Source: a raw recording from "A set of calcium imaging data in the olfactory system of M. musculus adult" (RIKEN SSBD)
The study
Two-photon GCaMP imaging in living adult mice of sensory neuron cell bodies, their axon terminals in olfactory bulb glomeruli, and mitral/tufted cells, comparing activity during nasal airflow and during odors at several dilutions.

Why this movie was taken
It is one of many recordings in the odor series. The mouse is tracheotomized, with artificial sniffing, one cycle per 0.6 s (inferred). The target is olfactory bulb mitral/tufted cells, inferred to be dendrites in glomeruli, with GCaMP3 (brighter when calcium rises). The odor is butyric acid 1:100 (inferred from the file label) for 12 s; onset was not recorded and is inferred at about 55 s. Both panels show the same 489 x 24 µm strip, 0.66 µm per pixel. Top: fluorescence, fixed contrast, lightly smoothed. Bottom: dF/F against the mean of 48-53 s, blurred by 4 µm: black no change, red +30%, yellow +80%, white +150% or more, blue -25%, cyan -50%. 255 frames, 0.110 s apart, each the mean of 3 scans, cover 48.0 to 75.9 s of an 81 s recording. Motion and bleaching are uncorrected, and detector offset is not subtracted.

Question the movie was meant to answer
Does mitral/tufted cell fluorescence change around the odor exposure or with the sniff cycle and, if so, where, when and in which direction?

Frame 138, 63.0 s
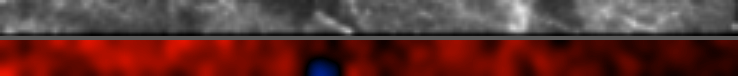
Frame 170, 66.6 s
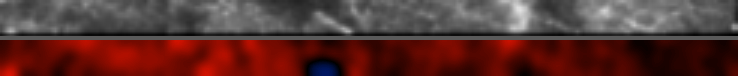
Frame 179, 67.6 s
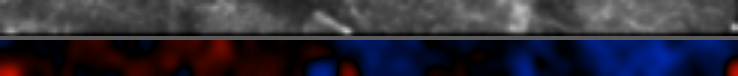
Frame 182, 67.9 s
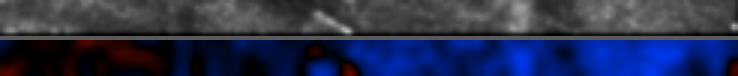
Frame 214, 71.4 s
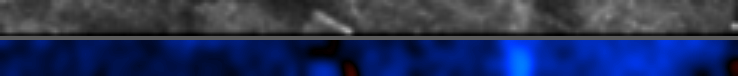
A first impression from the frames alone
Full-size sniff pulses at near-baseline mean during late odor collapse when odor ends: hidden loss of airflow sensitivity. Late in the odor these tufts average near baseline yet still swing about 9-11% per sniff, as before odor. After the inferred offset the swing shrinks to about 2%, then 3-4%. Inference: the pre-odor airflow pulse and the late-odor pulse look alike but may have different causes. Airflow sensitivity may already have been lost during the odor and replaced by odor-driven release, with offset exposing the loss. Other work attributes odor responses and mechanosensitivity to the same sensory neurons, so cross-adaptation is plausible. The swing partly returns while the mean recovers little, which suggests separable processes.

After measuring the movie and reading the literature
Sniff pulses nearly vanish when odor ends
In four of four recordings of one patch of mouse smell-circuit dendrites, one region's small pulse with every puff of air was about normal late in a 12-second odor, almost vanished within about one or two sniffs of the odor's apparent end, and only partly returned over the next eight seconds.

The cause of this effect is untested: no airflow-only probe during odor and no sensory-terminal movie exist here. What follows separates what is seen from what is inferred, for one field, one odor and presumably one mouse.

Mitral and tufted dendrites in this strip brighten with every artificial sniff, even without odor. In the tufts right of the compact profile the pulse is about 15% of baseline before odor and about the same at 61-67 s, late in the odor. Just after the apparent offset it falls to 0.005-0.021 in 4 of 4 movies, reaching the noise floor within about one to two sniffs, and it returns to about 0.065 by 75 s. A full-size pulse added to the same data is recovered in 4 of 4 movies, so the falling mean does not hide it. Each frame averages three scans and the panel is smoothed and display-scaled, but these act equally in every epoch. Motion, right-tuft saturation and dark background do not explain the loss. The left region keeps pulsing in phase, though its swing also falls by about 40-70%, so air was still arriving, at a strength that was not recorded.

Was airflow sensitivity already lost during odor, and hidden by odor-driven pulses? Some evidence fits. Columns whose odor response ran down most keep least swing, at p<0.05 in 3 of 4 movies. But this test was post hoc, is absent in the left half and is not significant without the right tufts. Loss does not follow odor peak, and late-odor swing follows pre-odor swing in 3 of 4 movies, as if the airflow pulse had survived. Pulse shape is the same in all epochs, so it cannot identify the cause. Suppression triggered by odor withdrawal would look the same, and post-odor inversion and decrement responses are known.

The claim of separate processes is not supported, nor excluded. Swing and mean rise together after offset, but beyond a shared time trend this holds in only 2 of 4 movies. The straight line from post-offset data over-predicts the pre-odor swing, so a single linear relation fails; indicator nonlinearity may add to the loss.

I put adapted input or gain at about 45%, offset suppression at 35%, indicator nonlinearity as main cause at 15%, and a change in airflow at 5%.

The nearest paper opened reports reduced odor responses after a long odor, attributed to peripheral input. What remains new is the airflow pulse followed across offset. The source paper, inferred to be Iwata et al. 2017, could not be read and may plot these traces. Stopping odor for one sniff at different times while imaging terminals would decide.

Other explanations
1. Offset-triggered suppression of M/T cells silences a pulse intact until offset; about 35%. For: mean drops to about 33% below baseline in the right tufts; post-odor inversion and decrement responses are in print; late swing follows pre-odor swing. Against: nothing decisive; the link to odor run-down in 3 of 4 movies slightly favours adaptation.
2. GCaMP3 nonlinearity as main cause: input pulse partly intact but calcium on the flat foot of the curve; about 15%, and a likely contributor. For: swing and mean rise together after offset. The post-only line over-predicts pre-odor swing in the right tufts (0.18-0.27 against 0.14-0.16), so one straight line does not fit all epochs; a curved, saturating relation could. Against: still needs a real fall in calcium. No calibration is possible here.
3. Air delivery changed at the odor valve switch; about 5%. For: no flow trace, and the left region's swing also falls by about 40-70%. Against: it keeps pulsing at the usual phase.
4. Motion, bleaching, saturation, offset, averaging or fitting; under 3%. Against: checks.

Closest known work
Nearest opened: PMC4585128. 30 s odor reduces later glomerular GCaMP2 odor responses for minutes, with cross-habituation, attributed to reduced peripheral input. Same: post-odor loss, peripheral cause proposed. Differs: tests odor pulses at 30 s or more, not airflow pulses in the first sniffs. What is left as new: following the sniff-locked airflow pulse across odor offset, cycle by cycle.
PMC13066794 (opened): post-odor OFF activity anticorrelated with ON. Differs: no sniff-locked amplitude in the passages read.
PMC8059884 (opened): suppressed M/T calcium nearly always accompanied by reduced glutamate signal. Differs: passages read do not follow airflow pulses after offset.
PMC8474650 (opened): bulb contributes to adaptation; some output glomeruli show off responses. Differs: no airflow-pulse measure in the passages read.
PMC6397952 (opened): some M/T cells signal concentration decrements between sniffs. Differs: spikes, concentration steps.
PMC13116878 (opened): basal glomerular activity is partly airflow-driven and varies by glomerulus. Differs: no offset test in seconds.
PMC7378796 (opened): sniff-locking of OSNs and M/T cells. PMC4672005 (opened): M/T responses change with adaptation.
Not open: PMC4299258 (Connelly 2015), PMC3761593 (Patterson 2013).

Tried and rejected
Waveform or phase as a label for airflow versus odor pulses: the same in all epochs, uninformative (a check's printout was cut off in FOV2_3). Odor peak as predictor of loss: none. Odor run-down as a strip-wide rule: not supported, absent in the left half. A common straight line or fitted floor linking mean and swing: the floor in a check comes from two points and is not a test; the post-only line misses the pre-odor value. Swing-mean coupling beyond a shared time trend: 2 of 4 only. Detector offset, motion and steep-fall fitting error: rejected. First motion script failed. Compact profile not relied on: 22-27% saturated early in odor.

